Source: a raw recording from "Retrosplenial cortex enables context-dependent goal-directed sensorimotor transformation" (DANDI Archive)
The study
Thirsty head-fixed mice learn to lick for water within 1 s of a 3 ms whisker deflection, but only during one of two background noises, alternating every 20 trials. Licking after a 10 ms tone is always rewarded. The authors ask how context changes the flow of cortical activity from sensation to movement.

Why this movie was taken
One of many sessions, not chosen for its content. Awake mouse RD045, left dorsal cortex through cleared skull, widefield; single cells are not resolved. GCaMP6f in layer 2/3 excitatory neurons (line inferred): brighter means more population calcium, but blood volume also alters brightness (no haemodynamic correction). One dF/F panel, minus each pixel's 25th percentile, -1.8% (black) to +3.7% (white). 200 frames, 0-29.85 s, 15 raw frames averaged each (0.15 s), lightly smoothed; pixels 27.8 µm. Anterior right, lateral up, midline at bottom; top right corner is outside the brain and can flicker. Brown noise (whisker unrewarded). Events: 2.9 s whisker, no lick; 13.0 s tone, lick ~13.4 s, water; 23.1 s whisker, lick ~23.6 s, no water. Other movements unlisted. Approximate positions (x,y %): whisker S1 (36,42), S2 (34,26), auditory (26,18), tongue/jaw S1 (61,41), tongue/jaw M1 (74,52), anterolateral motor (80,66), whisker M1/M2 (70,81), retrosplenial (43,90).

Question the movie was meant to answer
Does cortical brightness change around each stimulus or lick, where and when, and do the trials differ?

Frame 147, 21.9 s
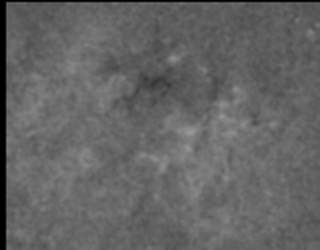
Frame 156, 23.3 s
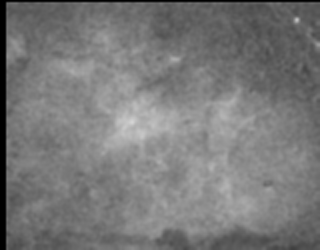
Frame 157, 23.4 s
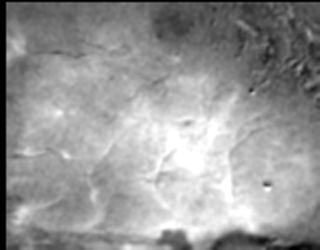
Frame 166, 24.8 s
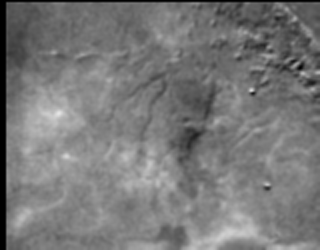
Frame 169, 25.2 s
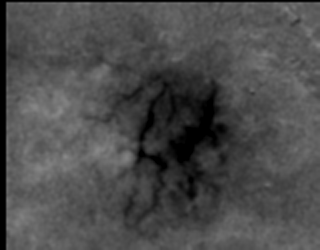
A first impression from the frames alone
Sensorimotor activity, and perhaps body movement, begins before the touch that the mouse appears to answer wrongly. Frames: at about 22.9 s, before the 23.1 s touch, auditory, medial whisker and mouth-related cortex are already raised. A faint dark notch seems to be present at the midline border; the same notch becomes strong when the brain shifts at 13.2 and 23.4 s. By contrast, the withheld-lick touch at 2.9 s arrives while whisker S1 is dim after the 1.8 s burst. Inference: the false lick may have been started partly internally, with an aroused or moving mouse more likely to lick, rather than being an error in reading the touch. The notes dated the midline distortion to 23.3 s. There is only one trial of each outcome.

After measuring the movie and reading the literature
Cortex raised before false lick, but no movement
In one trial the mouse's cortex was already brighter before a whisker touch that it wrongly licked to, but no brain shift was detected until after the touch, the midline 'notch' was only a passive patch, and two of five ignored touches also came on a bright cortex.

What could not be tested comes first: there is no face video, no native-rate recording and no whole session here, so small facial movement before touch, and any causal effect on the lick, remain untested.

A mouse that should ignore a whisker touch licked at 23.6 s. The first reader saw cortex already active before the 23.1 s touch, with a notch at the midline, and suggested that movement had begun.

The brightness is real, in this one trial: 89th percentile of the clip across the field and 98th in auditory cortex, against 15th and 12th before the withheld 2.9 s touch. Most of it is slow, climbing from -0.64% at 17-18 s to 0.66% at 20-21 s after the reward licks. Auditory and medial-whisker flashes ride on it; 5 of 118 other quiet whole-field steps were at least as large as the one into frame 154. Percentile subtraction makes all levels relative, and uncorrected blood signal may carry the slow part.

The movement is not supported. The notch hardly changes; it appears when surrounding cortex brightens (r=-0.98). With brightness removed and error taken from left-out frames, the displacement measure reads 1.4-2.1 SD in the last frame before touch, and 15-45 SD in frame 157. Adding 5% of a known shift gives 3.6-5.0 SD, so smaller shifts would be missed. My earlier 3 SD reading was in-sample and too tight. Across all movies, no licked event of 10 had a clear corner shift in the 0.9 s before it, against 3 of 10 unlicked events; within 1.8 s it was 1 and 4. A shift preceded the withheld touch at 1.8 s. The timing fits reaction: jaw opening takes about 103 ms in the rewarded context, and trials require 2-5 s without licks.

Does a high level go with licking? Among 10 GCaMP touches, 3 of 5 licked and 2 of 5 withheld began above the 80th percentile. All five regions lean towards lick (AUC 0.60-0.80; lowest p 0.15, motor cortex), so a modest bias is not excluded. There are only two false licks, both from this mouse, one from the 34th percentile.

That state biases licking is known. The source paper reports jaw and whisker posture before licked touches and reward-history effects; Jacobs and colleagues report a different cortical state before false alarms, with slightly lower mean fluorescence before choices. The paper subtracts the 250 ms before stimulus, so the absolute level is left open, not answered here. Best reading: a touch landing on ordinary raised activity, with detectable movement following it.

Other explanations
1. A primed or aroused state raised the chance of this false lick. For: high level here; AUC 0.60-0.80; paper's posture and reward-history effects. Against: the other false lick began from the 34th percentile and 2 of 5 withheld touches from the 82nd and 96th. Counts are too small to exclude it. About 20% for this trial.
2. Lick programme or body movement under way before touch (first reader). For: 1.4-2.1 SD in frame 154; ALM drifts up 0.50 to 0.94. Against: below the 5% injection response, corner at quiet level in frames 149-155, ALM rise shared by the whole field and ALM back to 0.77 in 155, lick about 0.5 s after touch. About 5-8%; face video is needed.
3. Notch as a motion sign before touch. Against: explained by surround brightness (r=-0.98). About 2%.
4. Frame 154 flash is touch-evoked through a clock error. For: near the peak (44,52)% of the 2.9 s response. Against: in 6 of 10 GCaMP touches wS1 rises by about 0.4 or more in the frame AFTER the stimulus frame, in 0 of 10 in the stimulus frame itself; 4 show no such rise. About 10%.
5. Rise purely blood. Possible for the slow part, unlikely for 150 ms focal flashes; no blood-sensitive channel to test.

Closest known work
Nearest: PMC13313688 (opened in passages): same task; pre-stimulus posture and correlations relate to licking. Not reported in what I read: absolute pre-touch brightness by outcome.
PMC7758730, Jacobs 2020 (opened in passages): widefield state before False Alarms differs from Correct Rejects (less 3-6 Hz power), read as readiness; mean baseline fluorescence slightly LOWER before choices, opposite to this trial. Visual wheel task.
PMC5088187 (opened in passages): pupil dilates before and during hit and false-alarm licks in a whisker Go/NoGo task.
PMC13733777 (opened in passages): more pre-stimulus activity in target than distractor wS1; not an outcome test.
PMC7901152, PMC10102016: abstract openings only, leads.
Left as new: nothing established; the absolute-level question remains open.

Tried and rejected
Could not be run: native 100 Hz frames, face video, whole-session outcome test, haemodynamic correction; F0 is absent, so shift cannot be given in micrometres.
Came out against the finding: notch regression, out-of-sample displacement, level rule across touches.
Came out partly for it: brightness trends AUC 0.60-0.80; in-sample displacement 3-3.6 SD, dropped because left-out blocks gave 1.4-2.1 SD. Raw templates mixed brightness with shift.
Averaging and projection: each frame averages 0.15 s, so 154 ends near 23.10 s and 155 may include touch; onset is known only to about one frame. Subtracting each pixel's 25th percentile makes levels relative to the clip, so post-lick dips can make other frames look high, and percentiles between clips are only roughly comparable. Neither creates the focal flashes, but contrast scaling makes the passive notch look like an event. The clips are excerpts, so counts are not session rates.

